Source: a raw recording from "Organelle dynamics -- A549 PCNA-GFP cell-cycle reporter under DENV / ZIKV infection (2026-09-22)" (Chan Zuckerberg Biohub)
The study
Live A549 human lung adenocarcinoma cells, endogenously tagged with PCNA-GFP (a cell-cycle reporter that marks DNA replication foci in S phase), were left uninfected (well C2, 28 fields) or infected at MOI 5 with Dengue virus (C3, 28 fields) or Zika virus (C4, 28 fields). Seeding was 70,000 cells per well. Imaging was in 3D on the mantis label-free and light-sheet microscope.

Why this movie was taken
It is one field of the Zika well, from a collection made to follow cells with this reporter with and without infection; it was not picked for what it shows and may be uneventful. Left: PCNA-GFP fluorescence (white), an archive projection that may not span the whole cell depth, at gamma 0.55, where the brightest parts can saturate. Right: label-free phase of the same field, one plane. No channel reports which cells are infected. 91 frames, 30 min apart, 3 to 48 h after infection; 0.227 µm per pixel. Contrast is fixed across movies; bleaching, drift and focus are uncorrected. Fields of one well can overlap, so they are not independent replicates.

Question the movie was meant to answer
The record states none for this field; broadly, how do PCNA signal, cell-cycle state and cell appearance behave over time in the Zika-exposed well, and do they differ from the uninfected and Dengue wells?

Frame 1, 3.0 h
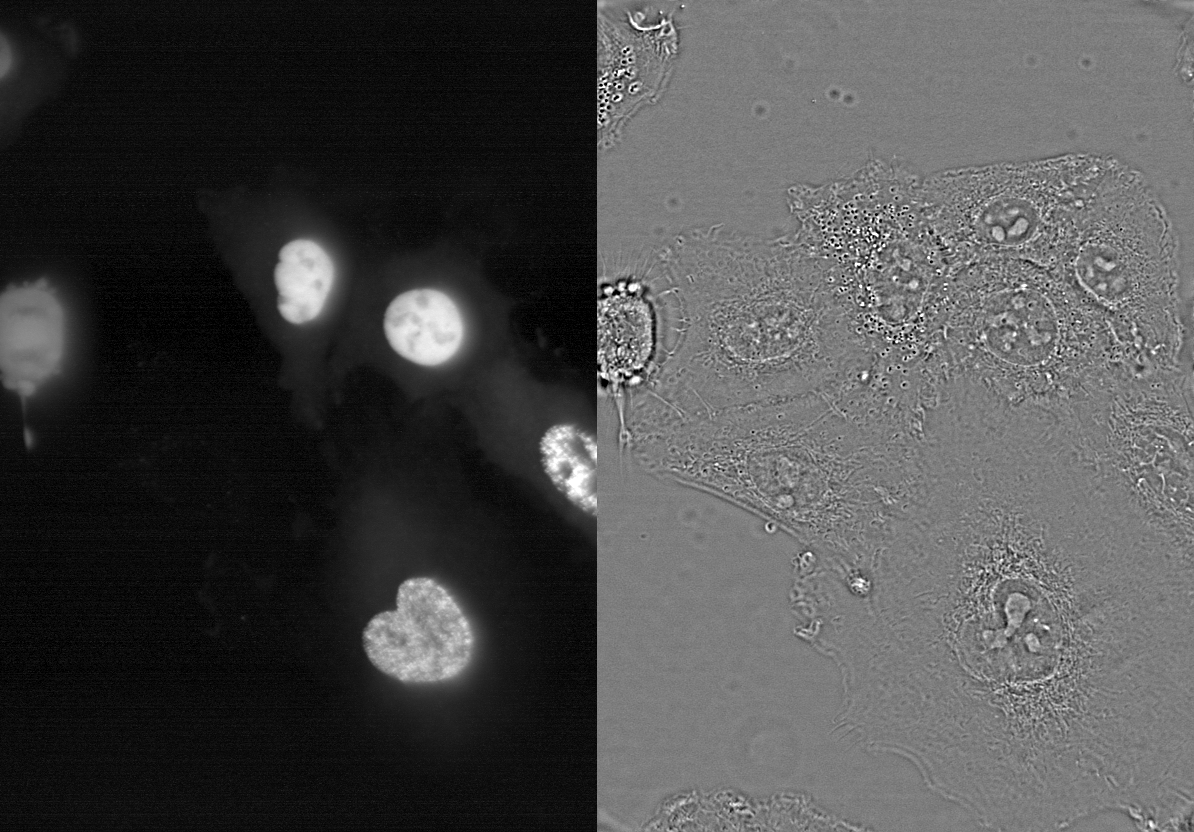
These A549 lung adenocarcinoma cells carry GFP on PCNA, the sliding clamp that rings DNA and tethers polymerases. Unloaded PCNA diffuses through the nucleoplasm in G1 and G2, gathers at replication sites in S phase and spreads through the cell once the nuclear envelope breaks down. Zika replicates its RNA on cytoplasmic ER membranes, so any effect on the host cycle must reach the nucleus indirectly. The experiment asks whether exposure alters S-phase progression, division or survival.

At 3 h the cells are unsynchronised. The large, spread cell's indented nucleus holds many fine foci, fitting mid S. The nucleus cut by the field edge has coarser clusters around dark nucleolar gaps, so it is at another point of S, which one frame cannot place because both early and late S can look clumped. Two neighbours have smooth PCNA excluded from nucleoli, so they are in G1 or G2; their strong signal hints at G2. The rounded cell, anchored by thin retraction fibres, has PCNA throughout its body, so it is probably mitotic, though a dying cell could look similar.

Phase shows at least four more nuclei, with nucleoli, that lack visible PCNA; those cells may be untagged or express too little. Most cells are flat and well spread, and one is packed with vesicles or droplets. Nothing yet identifies infection, which would be at an early stage.

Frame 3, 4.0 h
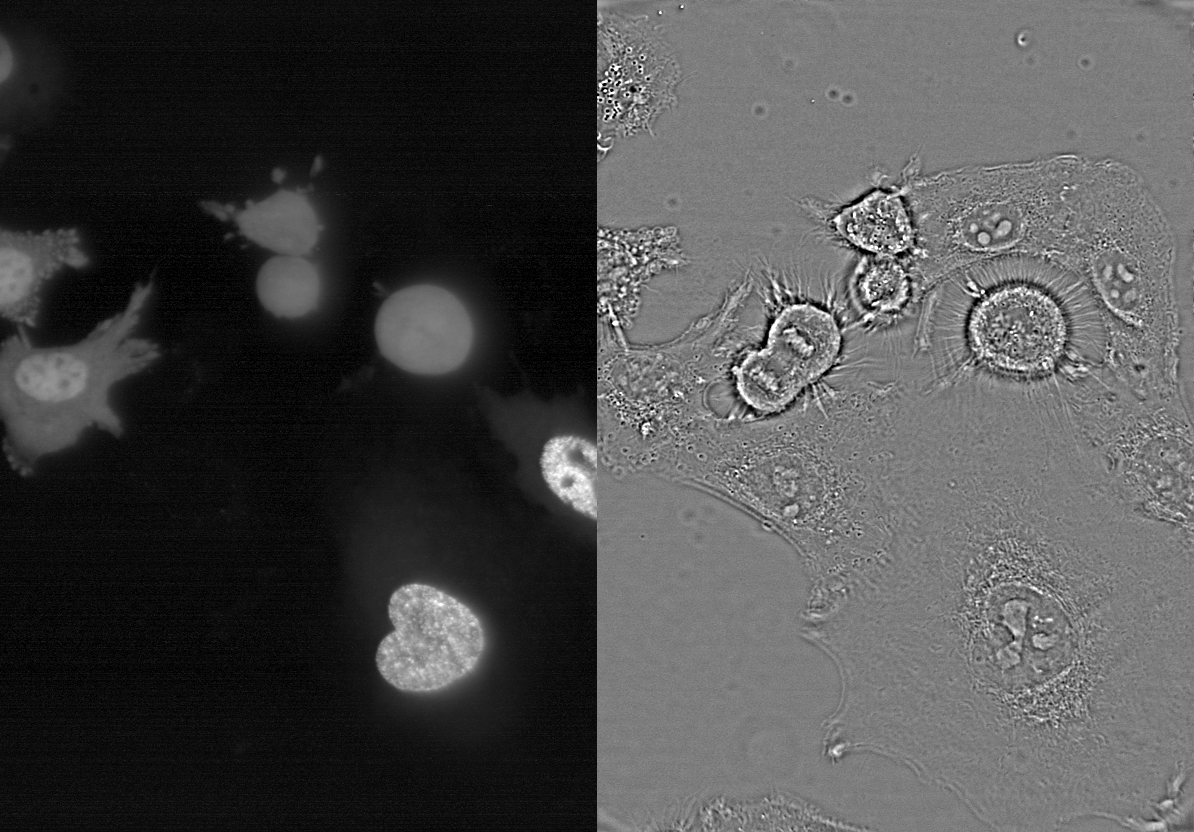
Four cells are dividing or have just divided, so mitosis proceeds in this Zika-exposed field at 4 h, though infection of these cells is unconfirmed. The rounded cell was indeed mitotic: it has produced two daughters that are respreading, and their nuclei are re-importing PCNA around reformed nucleoli, with much still cytoplasmic, as expected in early G1.

Both smooth-nucleus neighbours prove to have been in G2. The vesicle-rich one rounded by 3.5 h as envelope breakdown released its PCNA, and by 4 h has cleaved into two daughters whose PCNA is still diffuse. The other kept PCNA nuclear at 3.5 h and is now a mitotic sphere held by retraction fibres. Their dimming probably reflects PCNA spreading through the cell volume rather than its loss.

A PCNA-dark cell, still flat at 3.5 h, now shows two separated chromosome masses and a cleavage furrow, so it cycles without visible reporter. The large indented nucleus and the edge nucleus keep their foci, consistent with continuing S phase.

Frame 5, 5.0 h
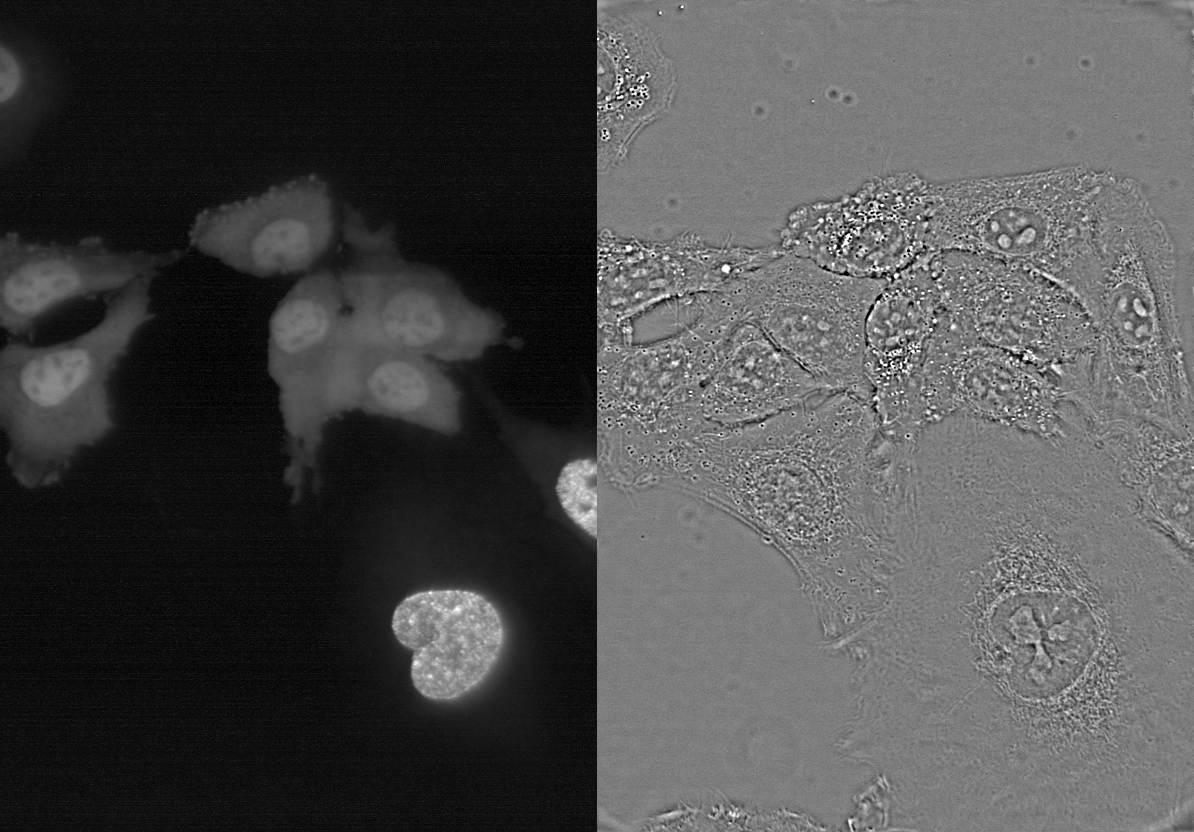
All four divisions finish, leaving eight flat daughters: mitotic exit and respreading proceed normally here at 5 h. The last mitotic sphere had cleaved by 4.5 h, its PCNA still diffuse in both blebbing daughters. By 5 h each has a nucleus enriched in PCNA with dark nucleolar gaps, so envelope closure and import took about one frame. The vesicle-rich pair followed the same course about half an hour ahead. The short-lived blebs are probably contractile cortex pushing the membrane out before adhesions rebuild, not apoptosis, since the cells spread and reform nuclei.

The PCNA-dark pair flattened by 4.5 h, with nucleoli visible again. All six labelled daughters, including the oldest pair, still hold much PCNA in the cytoplasm and show no replication foci, consistent with early G1.

The large nucleus remains in S phase; some of its foci look slightly larger and brighter, perhaps as replication moves toward later domains, though focus could contribute. Its indentation deepens while the cell stays spread.

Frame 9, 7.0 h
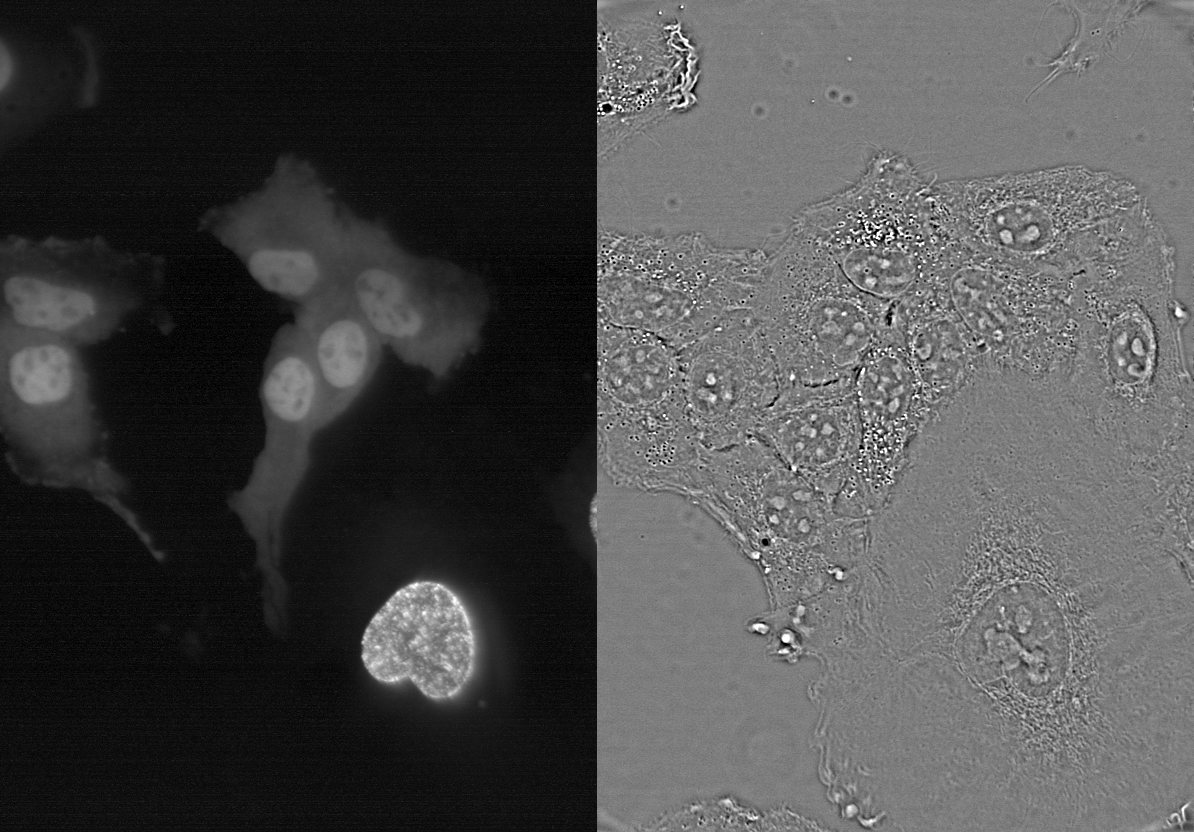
Another PCNA-dark cell divides within an hour, so mitosis is still running quickly in this field. The flat cell beside the free edge has rounded up on retraction fibres by 5.5 h, and by 6.0 h two nuclei with nucleoli lie in its place; its daughters are spread at 7.0 h.

The large cell advances through S phase. Its PCNA foci become brighter and more clumped, and from about 6.5 h many line the nuclear edge. This fits a move to mid S, when other cells replicate heterochromatin at the envelope and around nucleoli. The nuclear notch has opened again, so its earlier deepening was not a lasting trend.

All six labelled daughters remain focus-free. Nuclear PCNA stands out more clearly around sharper nucleoli, consistent with continued import and G1. They are also motile: two central nuclei draw together as a long process extends, and a left-hand daughter grows a thin tail. Nothing here distinguishes infection from ordinary growth.

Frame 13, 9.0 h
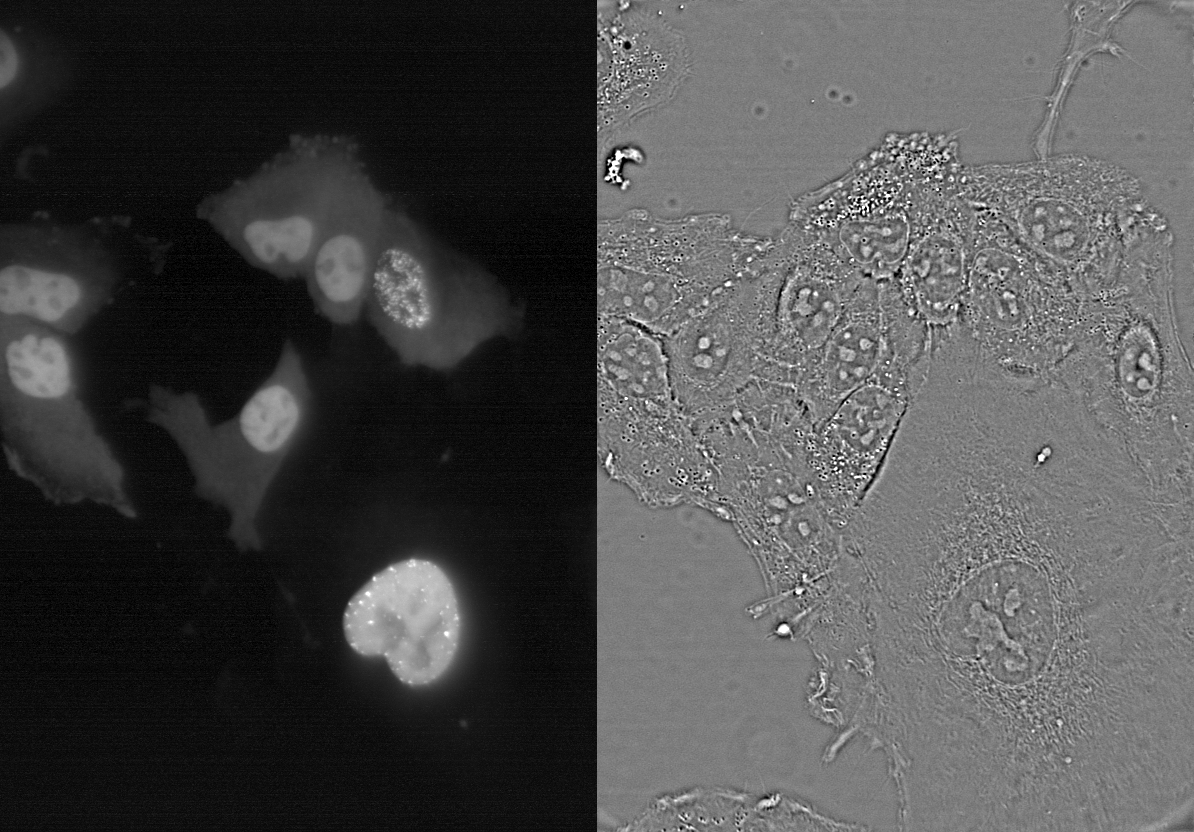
The large cell is finishing S phase. Its PCNA foci merge into fewer, larger clusters through 8.5 h, as expected when late heterochromatin replicates. Most are gone by 9.0 h: PCNA now fills the nucleoplasm evenly, nucleoli stand out dark, and only sparse spots remain, mostly near the nuclear edge. The cell is therefore at the S/G2 boundary, with those spots probably marking the last forks. The even glow suggests that clamps were released rather than destroyed; in other work, the ATAD5 complex unloads PCNA once synthesis ends (PMC6546911, PMC8080817). S phase lasted at least 5.5 h here.

One labelled daughter of the last mitotic sphere has probably entered S phase. Faint foci at 8.0 h become distinct by 8.5 h and persist, implying a short G1 of roughly 3.5 to 4.5 h after division. Damage repair could also recruit PCNA, but so many foci across the nucleus favour replication. The other five daughters remain smooth. The two central cells, recently close together, separate as one crawls away, spreading a forked lamella and withdrawing its long process.

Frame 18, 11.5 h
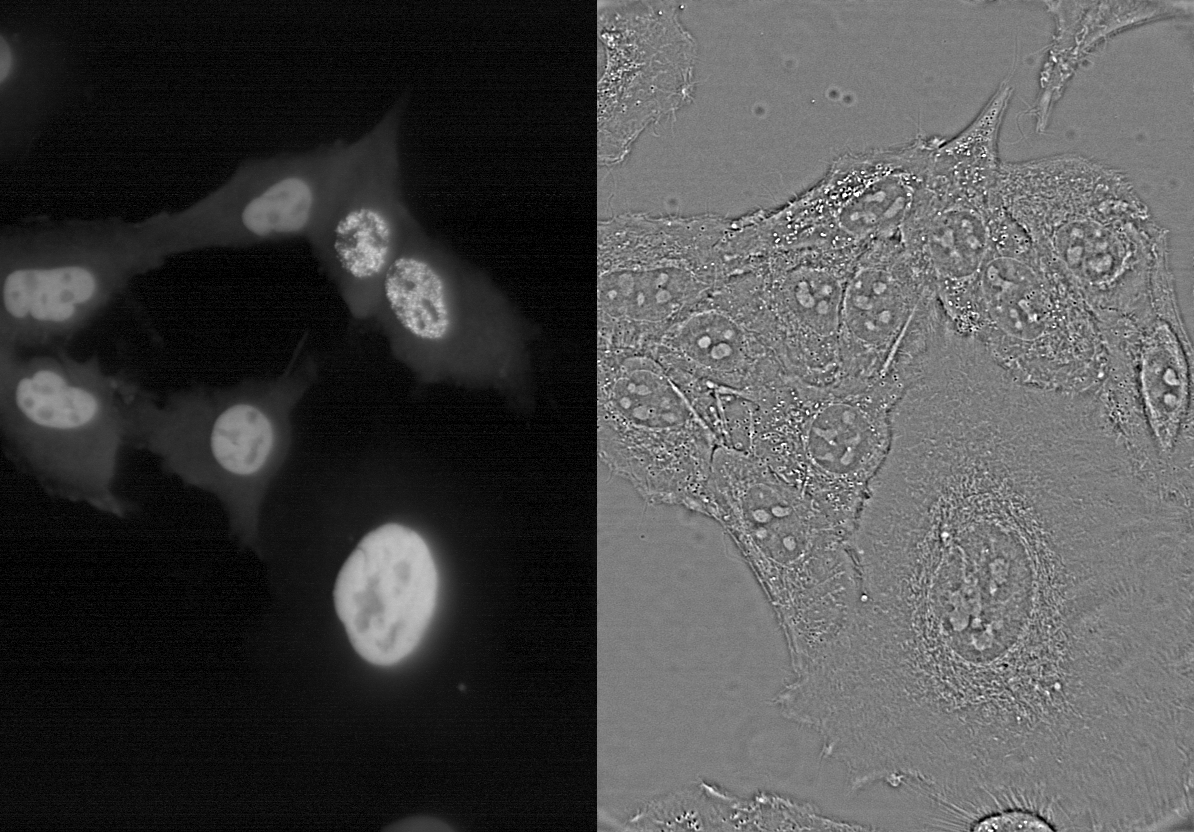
The large cell completes S phase and enters G2: the last PCNA spots at its nuclear edge dwindle through 9.5 and 10.0 h and are gone by 10.5 h, supporting the view that they marked the final forks. Its visible S phase therefore lasted about 7 h or more. PCNA stays nuclear, so the envelope is intact. By 11.5 h the notch has smoothed into an oval and the nucleoli are rearranged, perhaps because the nucleus turned or cytoskeletal forces changed.

A second labelled daughter enters S: faint foci at 10.0 h are plentiful by 10.5 h, about 5 to 6 h after division. The first keeps replicating, while the other four remain smooth and probably in G1, so G1 length varies among these daughters. The newly replicating cell also extends a tapered process into free space.

At the field edge a labelled cell has rounded up on radiating fibres by 11.5 h, probably for mitosis. Cycling continues without an evident block, but infection remains unconfirmed.

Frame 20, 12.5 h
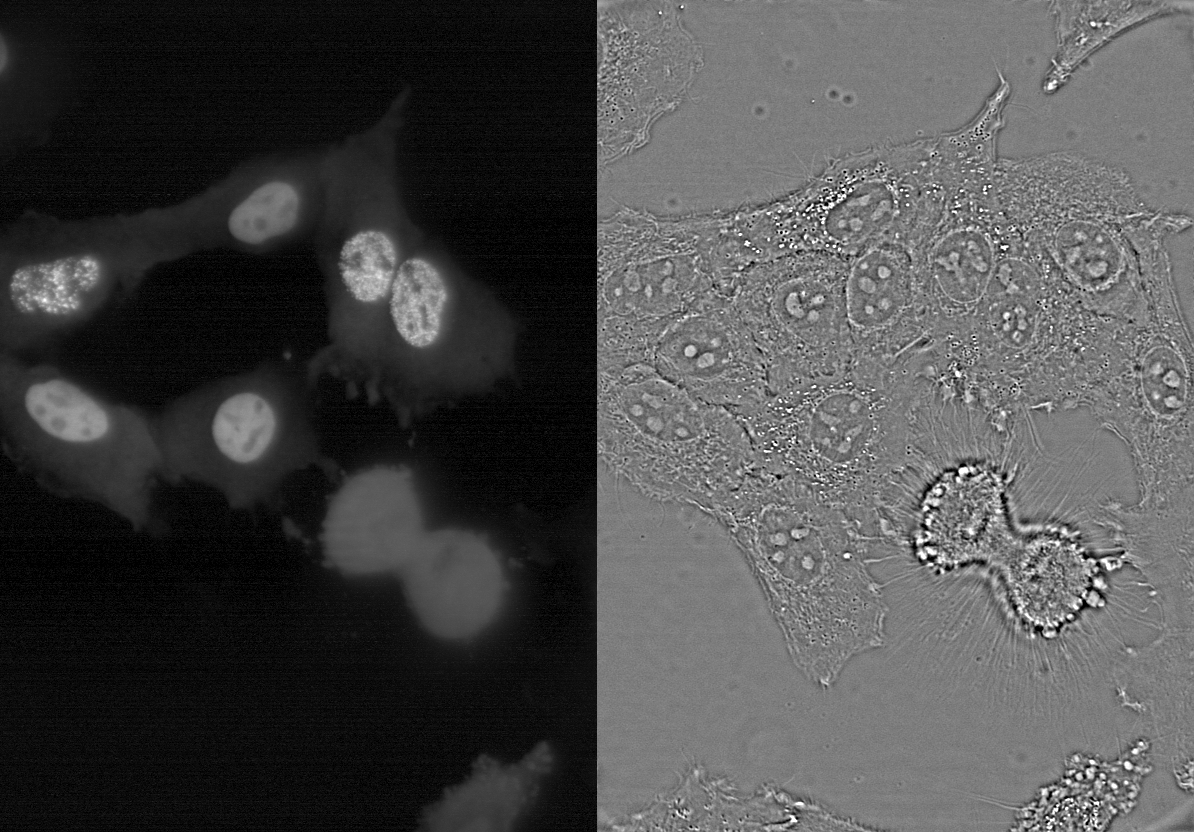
The large cell moves from G2 through mitosis to cytokinesis within an hour. Its PCNA is still nuclear at 11.5 h; by 12.0 h the envelope has broken down, PCNA fills the retracting body, and a dark bar marks the metaphase plate, whose compact chromosomes exclude PCNA. By 12.5 h two rounded halves are joined at a deep furrow, so chromosome attachment and the spindle checkpoint were resolved without an evident delay. The furrow cuts across the cell's long axis, along the former plate, and blebs around the halves probably vent cortical pressure. Visible G2 lasted only about 1 to 2 h. Retraction fibres keep the cell anchored, ready to guide respreading.

A third labelled daughter, one of the oldest pair, appears to enter S: its smooth nucleus acquires abundant foci between 12.0 and 12.5 h, about 9 h after division, further widening the range of G1 lengths. The two earlier entrants, sisters from another division, keep replicating and three daughters stay smooth.

At the field edge, a blebbing cell with diffuse PCNA is probably a daughter of the rounded cell, though death remains possible.

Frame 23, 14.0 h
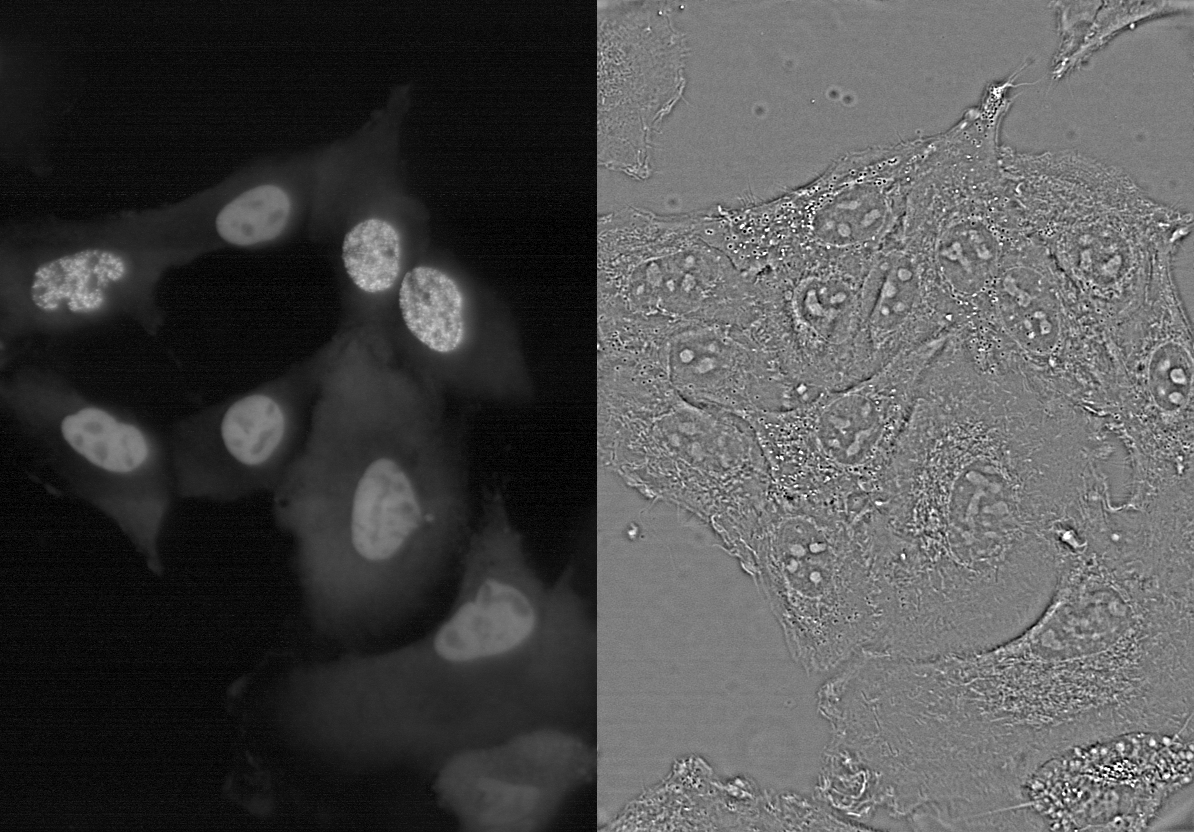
The large cell completes division, and its daughters move from cytokinesis into early G1. Both flatten within half an hour, probably using the retraction fibres as ready-made adhesions, and blebs persist only at their margins. Nuclear PCNA is barely above cytoplasmic at 13.0 h, then climbs through 14.0 h around dark nucleolar regions, so the rebuilt envelopes are importing it. Much remains cytoplasmic and there are no foci.

A tiny PCNA-positive body beside one daughter's nucleus at 13.5 and 14.0 h may be a micronucleus or a nuclear bleb. A speck about 1 µm across already lay near the mother's nucleus from about 6 h until mitosis, so the body may have been inherited rather than left by a chromosome lagging in this division. The other nucleus is indented, perhaps through uneven reassembly.

The blebbing edge cell has spread and gained a faint PCNA-enriched nucleus, favouring mitotic exit over death.

Three older daughters continue S phase. The leftmost has the coarsest clusters, yet its foci appeared only 1.5 h ago, so this clumped look, with dark gaps, belongs to early S. The adjacent pair began the same way and now shows finer, more even foci. The other three stay smooth, probably still in G1.

